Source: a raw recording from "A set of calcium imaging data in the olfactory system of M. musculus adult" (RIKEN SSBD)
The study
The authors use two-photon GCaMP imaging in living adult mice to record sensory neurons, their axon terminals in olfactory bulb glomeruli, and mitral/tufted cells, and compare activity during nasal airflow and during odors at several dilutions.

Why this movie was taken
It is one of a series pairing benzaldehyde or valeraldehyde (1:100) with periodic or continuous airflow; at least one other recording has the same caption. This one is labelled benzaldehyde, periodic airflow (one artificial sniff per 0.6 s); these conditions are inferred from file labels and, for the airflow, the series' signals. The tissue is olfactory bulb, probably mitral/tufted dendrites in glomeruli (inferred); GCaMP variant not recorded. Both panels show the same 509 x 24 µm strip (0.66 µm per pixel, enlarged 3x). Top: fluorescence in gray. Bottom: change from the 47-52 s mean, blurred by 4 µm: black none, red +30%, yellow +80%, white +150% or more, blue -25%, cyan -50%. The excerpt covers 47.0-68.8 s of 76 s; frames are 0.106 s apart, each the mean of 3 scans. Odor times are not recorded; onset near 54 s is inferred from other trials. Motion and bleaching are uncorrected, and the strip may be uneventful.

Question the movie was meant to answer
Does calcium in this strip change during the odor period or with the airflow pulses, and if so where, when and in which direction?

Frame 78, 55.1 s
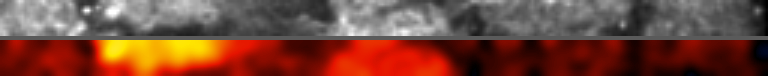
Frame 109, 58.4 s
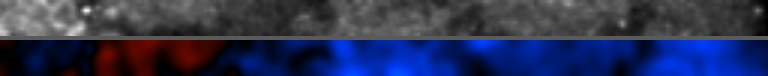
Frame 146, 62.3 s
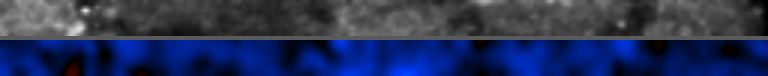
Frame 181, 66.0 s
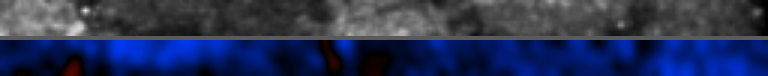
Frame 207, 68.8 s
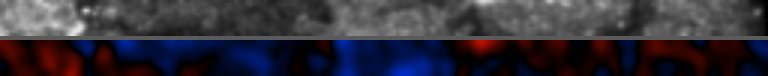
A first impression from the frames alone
The far end goes from last, to among the first, to later than last, and its lag then shrinks over seconds. Frames and notes: the far end trails before odor, is among the first to rise at 54.9-55.0 s and is already falling at 55.1 s while the middle glomerulus rises. After odor it is out of step: at 62.3 s it is near its mean while the rest of the strip is low, and at 61.9, 62.6 and 63.2 s it is low while the end glomerulus is high. The notes measure its lag behind the end glomerulus as almost 0.2 s at 62.2 s, about 0.1 s at 65.7 s, and slightly above pre-odor at 68.8 s. Inference: response phase itself seems to have a decaying after-effect of several seconds, similar in duration to the amplitude after-effects. Slow receptor adaptation, which would delay threshold crossing, or waning inhibition could do this. Phase coding of odors on an airflow rhythm is established; a relaxing post-odor phase memory is not explained by the background.

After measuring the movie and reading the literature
One glomerulus keeps a timing delay after odor
In all four recordings of one strip of a mouse's olfactory bulb, one small processing unit answered puffs of plain air late (by about 45-100 thousandths of a second) just after an odor ended, and the delay shrank over the next several seconds while four of its five neighbours settled within about a second.

First, what could not be tested. There is no odor or airflow trace, no no-odor trial, no manipulation of input or inhibition, and only one animal, so the cause is inferred and the effect is counted in one glomerulus.

What is seen is firm. Each glomerulus answers the airflow once per 0.6 s. Before odor the far-end glomerulus peaks 54-71 ms after the bright end. With benzaldehyde it rises among the first in 2 of 2 trials, but with valeraldehyde in 0 of 2. After odor it answers plain air late in 4 of 4 trials: +98, +46, +44 and +64 ms against its own pre-odor phase, shrinking to +46, +10, +5 and +35 ms by 67 s. Four of the five other regions are settled by 61.8 s with flat slopes, 16 of 16 region-trials; the far end settles at 64.6-65.5 s. A fixed-phase simulation gives no such shift, an injected delay is recovered correctly, 71 and 25 ms for 70 and 24, and other windows and cross-correlation agree. Averaging three scans, fixed scan order and drift of 0.4 um cannot create a decaying delay in one region.

The picture is not perfectly clean. In Val142 the lag falls to 15 ms and then rises to 47 ms; Bz139 already drifts -3.7 ms/s before odor; and two trials do not return fully. The excerpt ends before the outcome is known.

One correction: the delay starts during odor. It is +62 to +105 ms near 59.4 s in 4 of 4 trials and runs through the end of odor. With benzaldehyde, the sudden jump against the bright end comes partly from that end returning to its own time.

My reading is that the early part of each airflow response is lost and slowly returns. The recovery path fits a returning early component better than a pure change of phase or of size, and in benzaldehyde the rise is delayed more than the fall, 104 against 50 ms. This could be cells crossing threshold later under reduced drive, or an early-firing population going quiet; the pixels cannot decide. Reduced drive has evidence against it: the far end is late in valeraldehyde even while brighter than baseline, lag and amplitude are only weakly related once trends are removed, and a neighbour lost 43% of its amplitude without delay. So a phase memory independent of response strength is neither shown nor excluded.

The nearest opened paper, PMC4672005, reports smaller delays with adaptation during odor. What may be new is the delay of the plain-air response after odor and its return over seconds. The probable source paper and the odor-afterimage paper could not be opened.

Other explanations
1. Analysis artefact from low amplitude, sloping baseline, coarse sampling or window: null, injection, window and cross-correlation tests speak against it in 4 of 4. <3%.
2. Changed airflow clock or End reference: after odor End, Mid, MidR and Dim are within 28 ms of pre-odor phase with flat slopes, 16 of 16. <3%. Bz138 MidR does keep a steady -27 ms offset.
3. Motion or scattered light: drift about 2 display px (0.4 um); all 8 Far tiles shift late early after odor in 4 of 4 trials; the dark gap beside Far shifts -13, +1, -1, +18 ms. Focus was not tested; the small right-hand bead does shift late, but its modulation is only 2-6%. <5%.
4. Silencing of an early population (for example tufted) leaving a later one (mitral) in the same glomerulus: fits the straight-line path; 16 um tiles cannot separate intermingled dendrites. About 25%, not excluded; needs single-dendrite imaging.
5. Residual odor acting on this glomerulus: needs an odor trace, not available. About 8%.
6. Slow drift of Far's phase unrelated to odor: pre-odor slopes are -3.7, -0.4, -0.6, +1.9 ms/s, too small and inconsistent in sign to give 4 of 4; a no-odor trial of this length was not available. About 3%.
7. Phase memory independent of response strength (first reader): not shown.

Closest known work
Nearest opened: PMC4672005. Adaptation over repeated odor sniffs delays mitral/tufted spikes (median 4.1 ms; 15-24 ms for sharp responses). Same direction; there the delay is during odor and much smaller, and I found no post-odor recovery. Left as possibly new: a 45-100 ms delay of the plain-air response after odor that shrinks over seconds, in one glomerulus.
PMC7378796 (opened): putative mitral cells fire earlier with stronger excitation (269 to 207 ms); opposite sign, no post-odor course in the passages read.
PMC8059884 (opened): suppressed M/T calcium nearly always goes with suppressed glutamate input; some responses return slowly after odor; no airflow phase shift in the passages read.
PMC6597857 (opened): inhalation-linked timing and suppression; no post-odor phase in the passages read.
PMC3761593, odor afterimage (not openable), and Iwata 2017 (not found): whether either followed phase is unknown.

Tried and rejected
Artefact tests: null, injection, windows and cross-correlation, drift, gap and tiles. Simple amplitude or baseline control of phase: not upheld after detrending, nor by pre-odor cycles. Earlier raw correlations (lag-DC -0.46 to -0.91, lag-amplitude -0.65 to -0.84) used overlapping windows with shared trends and are not evidence of cause. Odor glomerulus after benzaldehyde: amplitude 0.29 of pre, phase moving -48 to +54 and -25 to +58 ms (2 of 2), opposite in direction to Far and unexplained. Automatic onset threshold fails in valeraldehyde; not used. Frame times rounded to 0.106 s add a small error to absolute phase, cancelled in region-to-region lags. Raw-data handling: averaging 3 scans blurs fast edges equally everywhere; scan-position offsets are fixed and cannot decay; the 68.8 s end of the excerpt hides whether recovery completes.

